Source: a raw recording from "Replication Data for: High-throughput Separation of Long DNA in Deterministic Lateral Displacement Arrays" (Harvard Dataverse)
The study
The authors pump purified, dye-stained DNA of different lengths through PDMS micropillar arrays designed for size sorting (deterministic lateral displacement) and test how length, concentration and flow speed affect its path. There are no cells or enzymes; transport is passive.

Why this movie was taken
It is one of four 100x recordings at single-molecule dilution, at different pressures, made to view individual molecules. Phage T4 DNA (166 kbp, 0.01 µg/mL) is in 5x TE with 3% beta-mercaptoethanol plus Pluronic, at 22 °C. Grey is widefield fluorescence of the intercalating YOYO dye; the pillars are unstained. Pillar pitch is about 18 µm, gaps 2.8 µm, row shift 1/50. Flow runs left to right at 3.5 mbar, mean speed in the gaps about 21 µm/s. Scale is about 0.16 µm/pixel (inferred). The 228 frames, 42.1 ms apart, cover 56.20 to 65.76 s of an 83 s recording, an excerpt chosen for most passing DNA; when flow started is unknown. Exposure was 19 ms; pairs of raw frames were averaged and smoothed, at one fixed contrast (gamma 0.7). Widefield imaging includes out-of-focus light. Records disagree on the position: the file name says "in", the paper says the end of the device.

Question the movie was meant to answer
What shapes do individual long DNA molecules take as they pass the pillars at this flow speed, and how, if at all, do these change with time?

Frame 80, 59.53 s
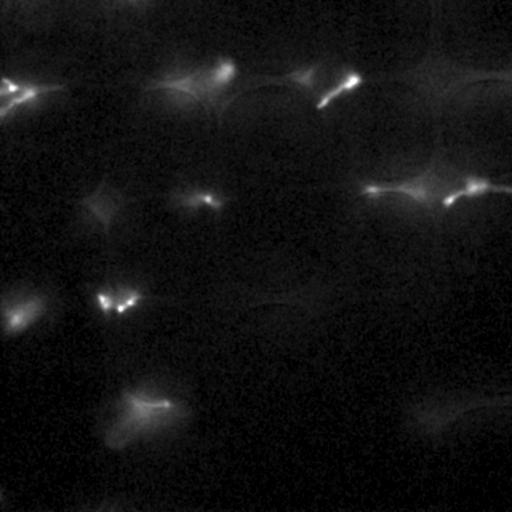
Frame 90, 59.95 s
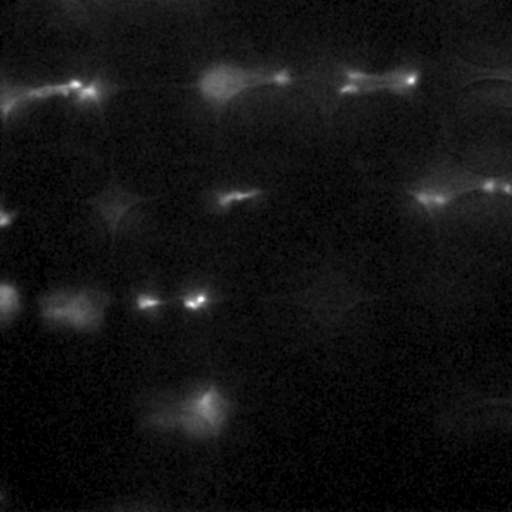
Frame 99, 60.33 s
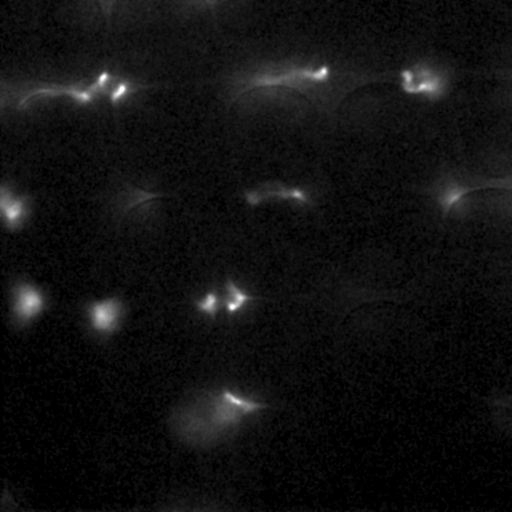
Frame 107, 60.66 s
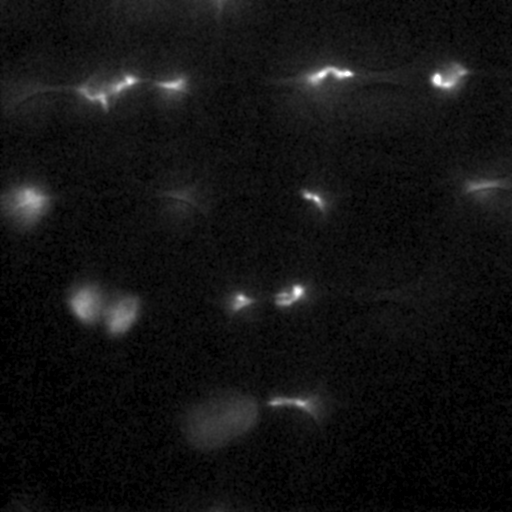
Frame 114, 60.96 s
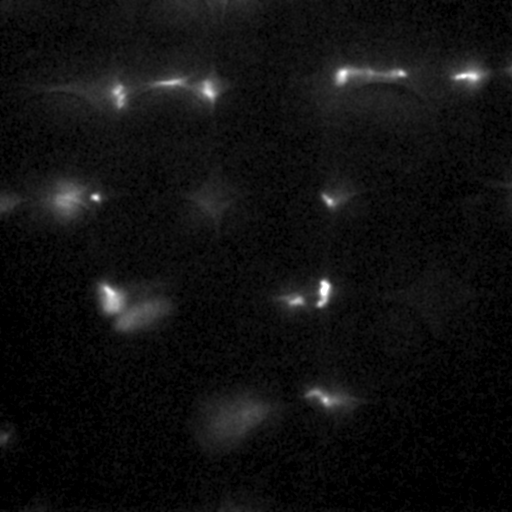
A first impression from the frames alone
One slow coil seems to take longer for each successive pillar period as it blurs. Following the hazy body between centres of the wide spaces, I estimate about 1.3-1.4 s for the first period, 1.7-1.8 s for the second and about 2.2 s for the third. It also turns from a fairly bright clump into an even disc. It repeatedly sits off the lane midline in the wide space. It may be moving to slower fluid near the floor, ceiling or pillar wall. Flexible polymers in pressure-driven flow are generally expected to migrate away from walls, so steady movement toward slow fluid would be unexpected. Its overlap with the bright clump near 61.6-62.1 s could have displaced it, or could have swapped identities.

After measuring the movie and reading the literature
One blurred DNA coil slows between pillars
One blurred DNA molecule took longer over its later pillar periods while a neighbour at the same time did not, probably because it lingered in still fluid between pillars; only 2 of 10 trackable molecules slowed in this way, and whether it moved in depth could not be tested.

What cannot be said comes first: depth was not measured, and the proposed link between blur and slowing was not supported. With one value per molecule (13 tracks) longer stays did not go significantly with blur (P=0.26), nor did changes in stay follow changes in blur within molecules (P=0.14).

What is seen is one T4 DNA coil slowing. It takes 1.86 s and then 2.30 s between centres of the wide spaces, with the same order at 8 of 8 reference positions. The earlier period, about 1.4 s, is partly out of view. Measured at throats the change is a step, 1.47 to 2.19 s, then roughly level by extrapolation. A molecule in the next lane over the same seconds stayed near 1 s, so the flow had not slowed. The coil and the clump that overtakes it keep to their own sides of the lane, so a swap is unlikely.

Most of the added time is spent in the wide spaces: 0.91, 1.44 and 1.63 s. But entry into the throats also slowed once, from 0.144 s to 0.20-0.24 s with no further trend. The coil lies 12-19 px to one side of the midline in all 3 wide spaces, furthest in the second. Sharpness falls mainly between the second and third, after the main slowing.

The slowing is not typical. Of 10 tracks with two or more periods, 2 lengthened each time by more than a frame: this coil, and the clump, which became sharper as it slowed. Four of 5 blurred tracks had a period above 1.2 s, but so did 3 of 8 sharper ones, and one blurred track was fast. At 20 mbar 3 of 5 hazy coils lengthened, as did 3 of 5 others.

The best reading is variable lingering in the pockets between pillars, about 60%. Mean stay rises with mean lateral offset across 13 tracks (0.69, P=0.01), though not within tracks, and about five bodies at 100 mbar hang in wide spaces by eye. Slow fluid near floor or ceiling may add to it, and would better explain the slower throats. A push from the clump is a single event; the coil's leading edge was already at rest with the clump's peak 18-38 px behind.

The source paper, the nearest known work, describes DNA blobs in low-flow areas between pillar rows. Only individual transit times are added here. Image averaging cannot produce the timing, but projection hides depth and the excerpt cuts the track. Depth-resolved tracking of many coils is needed.

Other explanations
1. Migration to slower fluid near floor or ceiling (first reader): about 20%. For: blur and radius are highest in the last wide space, and throat entry is slower after the first throat. Against: throat entry then has no trend (0.215, 0.237, 0.198 s), and blur is not significantly linked to dwell across or within tracks. Depth untested.
2. Push from the overtaking clump: about 12%, may combine. For: the offset rises from +12 to +19 px and dwell steps up at that encounter. Against: the leading edge had already slowed to rest at x about 221 by frames 128-132 with the clump's peak 18-38 px upstream, although their haloes touch and slowing on entering a wide space is normal. One event; cause untested.
3. Identity swap: about 3%; sides preserved, intensities uninformative.
4. Change in coil shape or stretch altering the centroid rather than the flow it samples: about 4%; it is drawn out at frames 116-128.
5. Global flow slowing: about 1%; one contemporary control.
Chance: one coil was picked from a busy excerpt, and three periods rise in order 1 time in 6 by luck.

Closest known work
Nearest, PMC9611613 (opened; source): same device and DNA, blobs in slow zones between pillars. Left as new: only the transit times of individual coils, and their lack of a common trend.
PMC10893274 (opened at keyword passages): stagnation zones between pillars in line with the flow, with DNA accumulating and shedding; concentrated lambda DNA with elastic vortices, not dilute T4.
PMC12177873 (opened at keyword passages): theory of particle speeds from non-uniform flow and Brownian motion in slanted pillar arrays; rigid particles, no DNA imaging.
PMC10203338 (opened at keyword passages): polymer entrapment and clogging in micromodels, not transient slowing.
PMC6403976 (not opened, abstract in search): simulated chain polymers in Poiseuille flow.

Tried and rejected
My first draft said throat transit did not lengthen; four equal-distance entries show it rose once after the first throat, so that argument was withdrawn. It also relied on passage-level correlations; by track the blur link is not significant. Windowed cross-correlation was too noisy for a flow test. Two-Gaussian tracking fails at frames 117-133. Fitted intensity does not test identity and rises after frame 200, plausibly from neighbouring light.

Processing: pair averaging, 1 px smoothing and fixed contrast cannot create half-second timing changes, but the sharpest peaks approach saturation, which affects sharpness values, and projection through depth hides z. The excerpt was chosen for most DNA and cuts off the first and last periods, and the coil was chosen after viewing. Hazy and sharp classes at 20 mbar were picked by eye.

